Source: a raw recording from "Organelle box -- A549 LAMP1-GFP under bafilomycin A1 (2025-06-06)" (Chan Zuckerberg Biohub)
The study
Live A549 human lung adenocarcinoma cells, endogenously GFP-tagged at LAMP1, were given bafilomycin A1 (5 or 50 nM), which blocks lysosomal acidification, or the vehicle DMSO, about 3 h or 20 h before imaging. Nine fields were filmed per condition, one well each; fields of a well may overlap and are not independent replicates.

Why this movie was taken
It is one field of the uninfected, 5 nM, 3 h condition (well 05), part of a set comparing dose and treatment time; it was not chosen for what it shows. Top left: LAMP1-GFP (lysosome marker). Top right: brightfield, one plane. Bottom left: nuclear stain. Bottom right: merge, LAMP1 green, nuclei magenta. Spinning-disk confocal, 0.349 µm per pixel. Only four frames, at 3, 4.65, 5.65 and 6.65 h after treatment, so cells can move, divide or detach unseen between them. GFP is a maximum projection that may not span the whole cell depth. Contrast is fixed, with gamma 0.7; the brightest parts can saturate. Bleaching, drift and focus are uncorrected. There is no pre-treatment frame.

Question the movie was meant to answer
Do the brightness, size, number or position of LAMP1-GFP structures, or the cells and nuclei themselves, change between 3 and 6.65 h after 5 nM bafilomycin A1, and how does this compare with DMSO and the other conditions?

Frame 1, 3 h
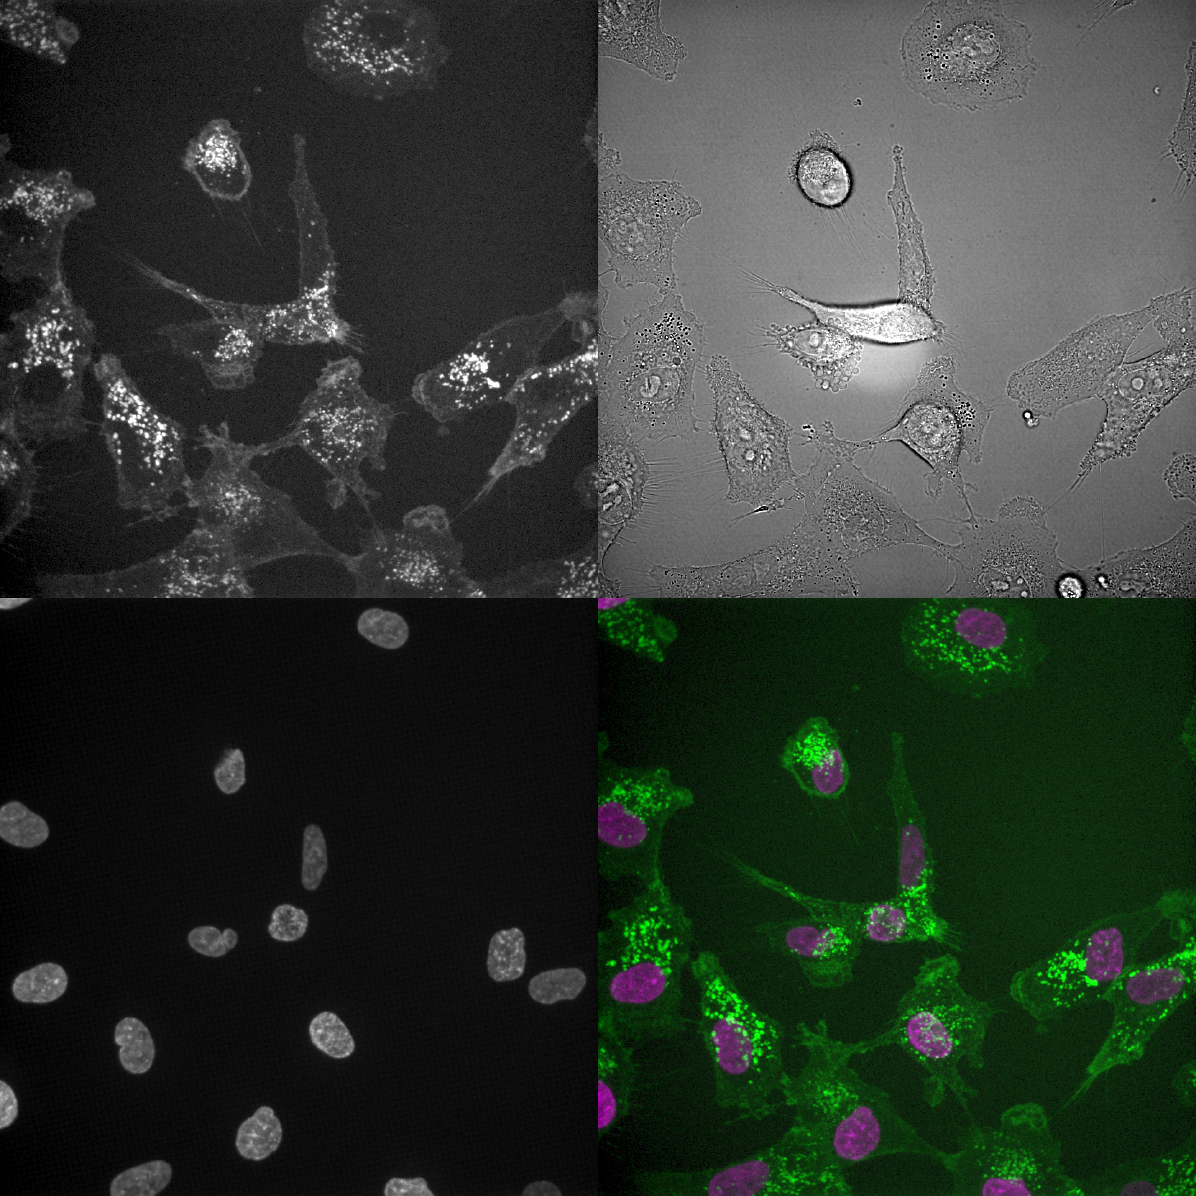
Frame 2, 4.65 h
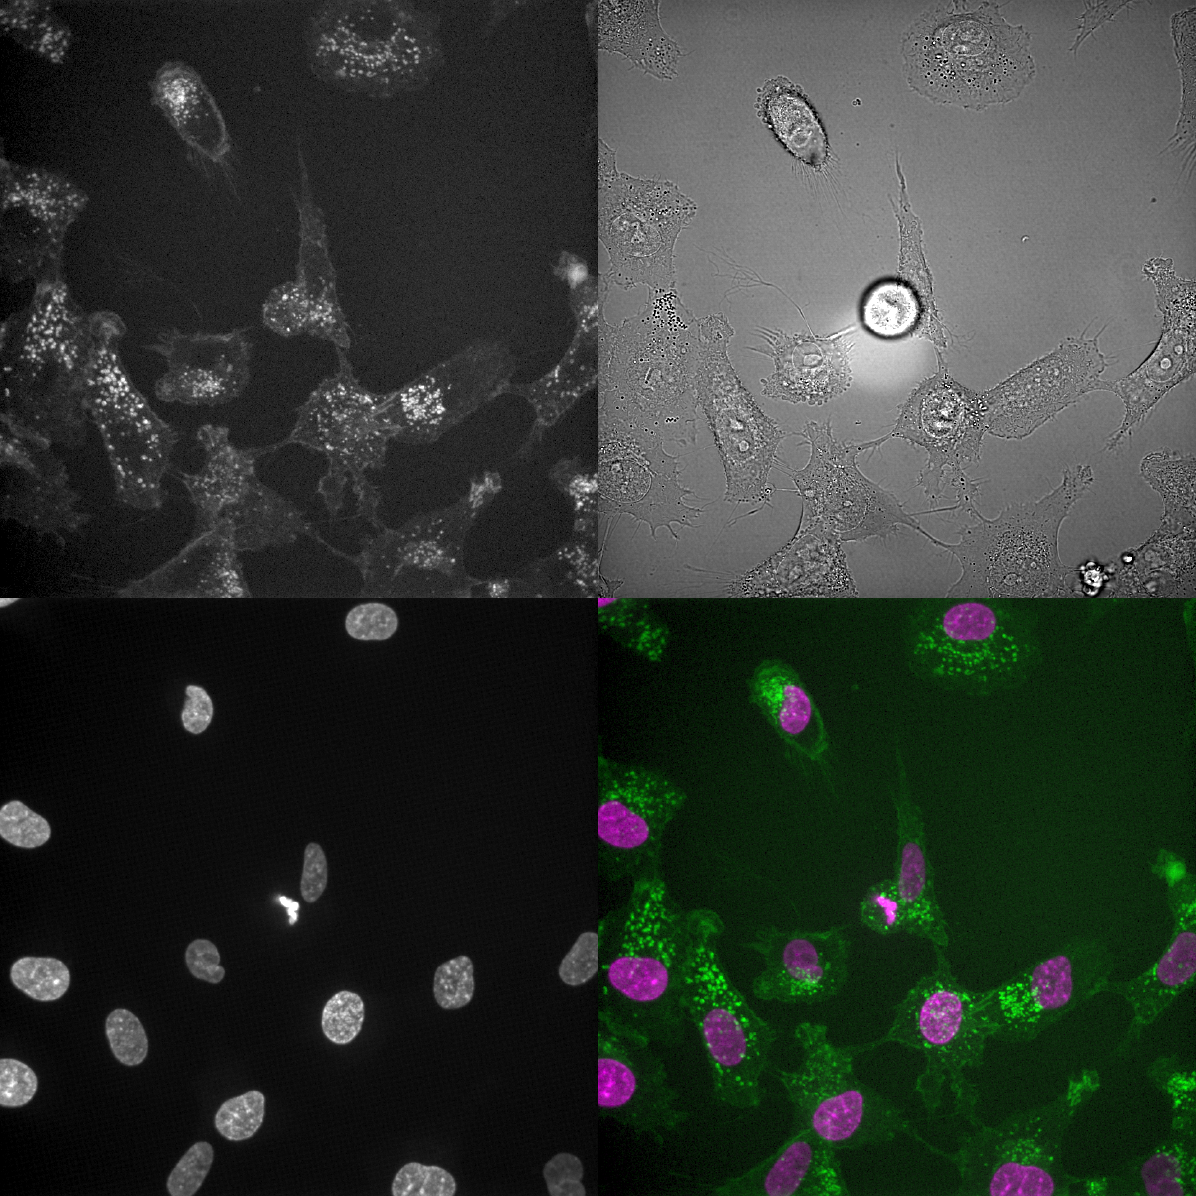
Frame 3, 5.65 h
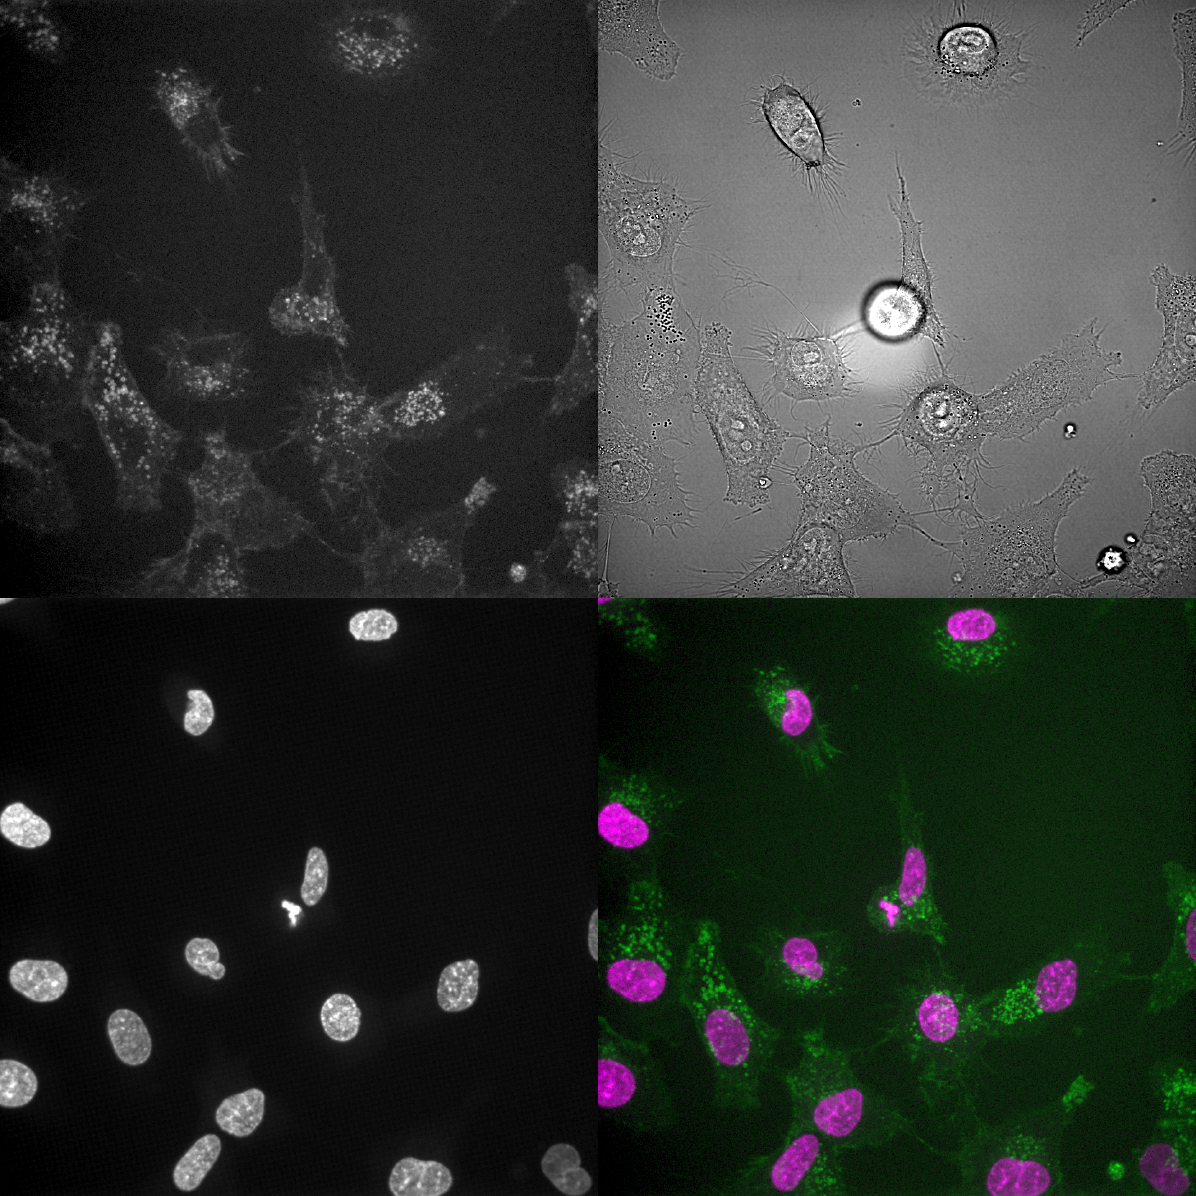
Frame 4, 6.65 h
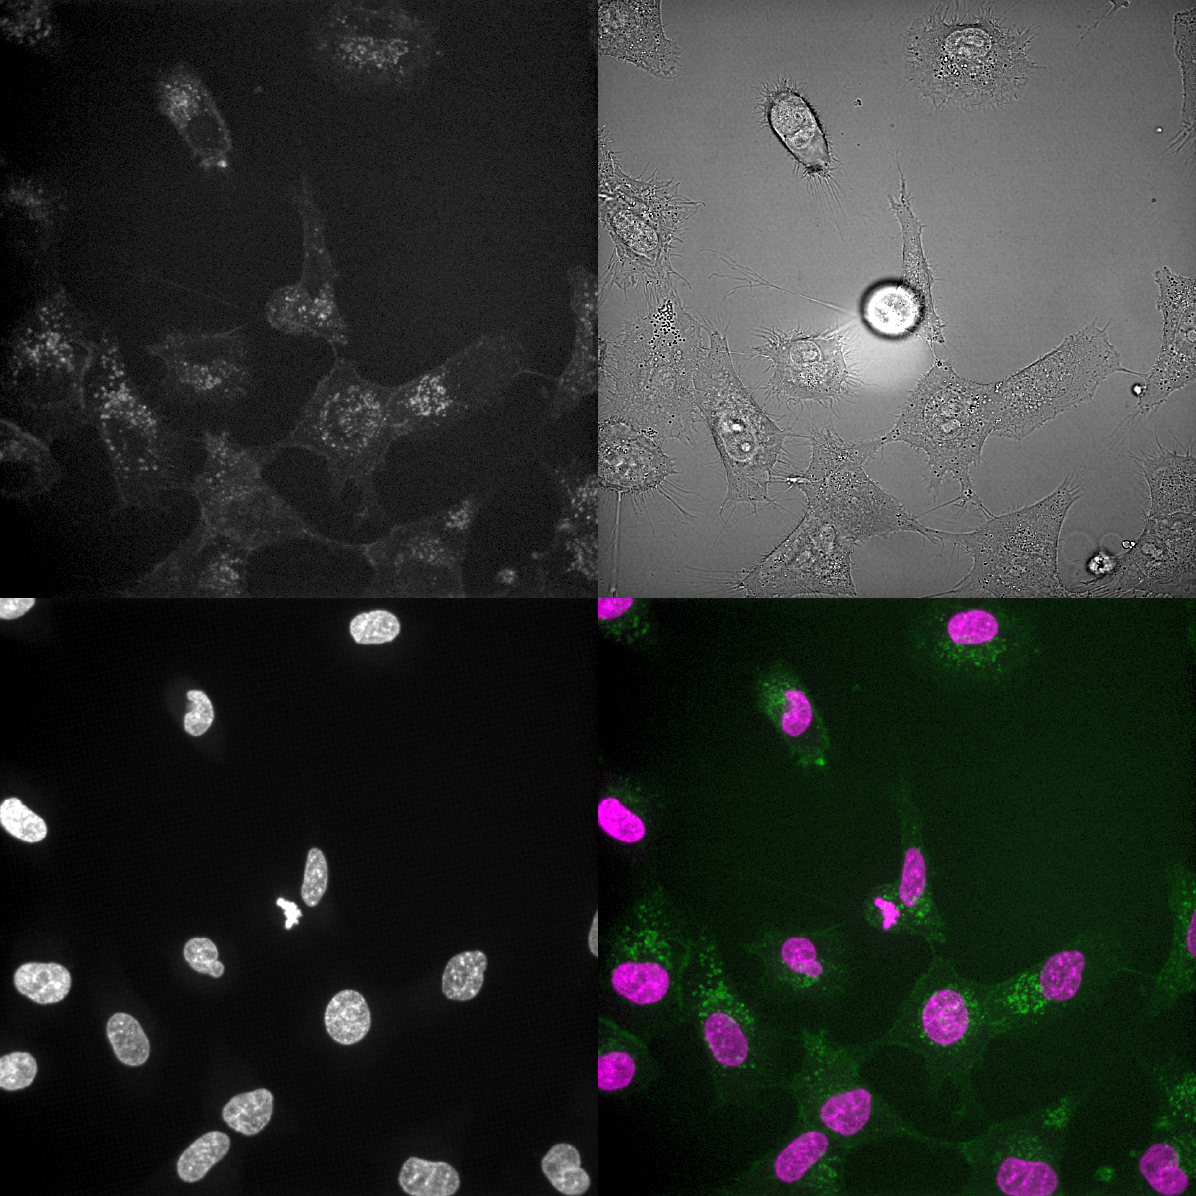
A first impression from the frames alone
Mitotic chromatin keeps nearly the same armed shape and orientation for 2 h, without a plate or anaphase. Seen: a cell with coarse chromatin at 3 h is round by 4.65 h. Its very bright, compact chromatin shows a similar irregular, branched outline with a similar tilt at 4.65, 5.65 and 6.65 h, and is only somewhat broader at the end. Known: chromosomes normally oscillate, congress and rotate with the spindle within minutes, and a mitosis lasting this long is usually checkpoint-held. Inference: the near-constant shape goes beyond a simple delay and would fit a collapsed, monopolar or poorly dynamic spindle, or a cell dying in mitosis while still smooth and round. Candidate causes are bafilomycin, the DNA dye, repeated light, or a pre-existing aneuploid defect. With three snapshots, movement in between could be missed.

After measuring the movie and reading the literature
One cell stalls in division for two hours
One cell entered division but its condensed chromosomes had nearly the same bent outline and tilt in three images spread over two hours, with no daughter cells seen; the cause is untested, and because cells in the vehicle-treated film also slowed down, it cannot be put down to the drug.

The cause of this stall could not be tested: no mitosis was recognised in the two DMSO movies opened, and there is no dye-free control or spindle marker. What is seen is one cell, 1 of 2 mitoses recognised in 6 movies. It is round at 4.65, 5.65 and 6.65 h and holds one bent mass of chromosomes, with no plate and no daughters.

Its tilt is steady to about 10-15°. Unrotated, its outlines overlap by 0.74-0.82 over time, against 0.35-0.40 with an unrelated mitotic figure. When free rotation is allowed, the unrelated figure reaches 0.66-0.70 against 0.79-0.83, so constancy of shape alone is only moderately above chance likeness. Area also varies, 39, 32 and 51 µm², and lobes appear late.

Could processing have made it? The GFP panel is a maximum projection; whether the nuclear panel is one is not stated. A round cell is tall, so limited depth or projection could make a tilted plate look bent, hide part of the chromatin, or change its apparent area; one arm is blurred in frame 2. Saturation and gamma hide movement inside the mass. Four frames hide movement in between. None of these readily gives the same tilt three times in a moving figure, but a still, tilted plate is not excluded.

Did the whole field slow down? Comparing 1.65 h before with 2 h after 4.65 h, median speed of interphase nuclei fell in 5 of 5 movies begun at 3 h, including DMSO (1.95 to 1.19 µm/h) and this one (3.49 to 0.56). Outlines became steadier in 4 of 5, but not at 50 nM; texture became much steadier only in two 5 nM movies; DMSO slowed least; DMSO 20 h went the other way, on 3 matched nuclei. That DMSO 20 h field ended in widespread blebbing and rounding. So session stress is plausible, not shown.

The second mitosis, same well, has a plate at 3 h, a bar at 4.65 h, and then one dense mass in a re-spread cell. No anaphase was seen, though one could have been missed. Its chromatin changed shape (overlap 0.60-0.70 in frames 1-3 and 2-4), which speaks against a general freezing of mitotic chromatin.

The nearest opened paper shows that strong blue light prolongs mitosis and delays alignment, by minutes. Left as new is one cell with a bent figure at three samples. Session stress is my leading cause at about 0.45; a bafilomycin effect stays at about 0.12. Dense, low-light, dye-free filming of DMSO and bafilomycin mitoses with a spindle marker would decide it.

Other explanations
1) Spontaneous or aneuploid mitotic defect: about 0.20. For: a single cell of a cancer line. Against: the only other mitosis recognised, in the same well, also showed no anaphase. 2) Cell dying or halted in mitosis: about 0.13. For: compact, saturated, nearly constant chromatin. Against: smooth outline, no blebs or fragments, LAMP1 puncta differ between frames; no viability dye. 3) Bafilomycin-induced stall: about 0.12. For: 2 of 2 recognised mitoses are in 5 nM bafilomycin, and the DMSO slowdown was the mildest of the five 3-h movies. Against: both are in one well, and no mitosis was recognised in the DMSO or 50 nM movies, so there is no comparison. 4) Under-sampled movement or ordinary delay: about 0.10. For: three snapshots, saturated core, unrelated figures can overlap by up to 0.70 when rotated freely. Against: same tilt at 3 of 3 samples. A collapsed or monopolar spindle is a possible state under several of these and is untested.

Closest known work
Nearest that I opened: PMC10620154 (passages): RPE1 cells on a spinning disk; strong 488-nm light prolongs mitosis (28.8 min on average, 19.8 with ascorbic acid) and delays chromosome alignment. Same: mitotic delay under fluorescence imaging without visible death. Differs: dense sampling, minutes not hours, no bafilomycin or DNA dye. What is left as new: only that one A549 cell kept a bent chromatin outline and tilt at three samples over 2 h. PMC11468280 (opened, passages): Hoechst 33342 can inhibit proliferation (significantly at 57 nM by its abstract) and phototoxicity is not excluded with high-resolution objectives; the dye used here is not named. PMC8414588 (opened, passages): lysosomes and autophagy in mitosis; no such figure in the passages read. Not opened, abstracts only: PMC3149067 (extended metaphase leads to chromosome scattering), PMC7098889 (mitotic slippage), PMC5109251 (bafilomycin, G1 arrest in liver cancer cells).

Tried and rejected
Drift or spliced frames: drift <=0.3 px, yet LAMP1 spots and neighbouring nuclei change. Stain brightening as cause of the broader last frame: not sufficient, since frame 3 is smaller with brighter stain. My earlier use of unequal intervals overstated the rise in outline and texture persistence; replaced by a check. Matching lost nuclei (main 7 of 11, 50 nM 7 of 10 in the first interval), and fast nuclei are the likelier losses. The automatic bright-object count missed this cell in frame 3 and the other mass in frames 3-4, so absence elsewhere rests on viewing the sheets and is not a proven zero. Brightfield phase correlation for frames 1-2 (129 px) was implausible and not used.

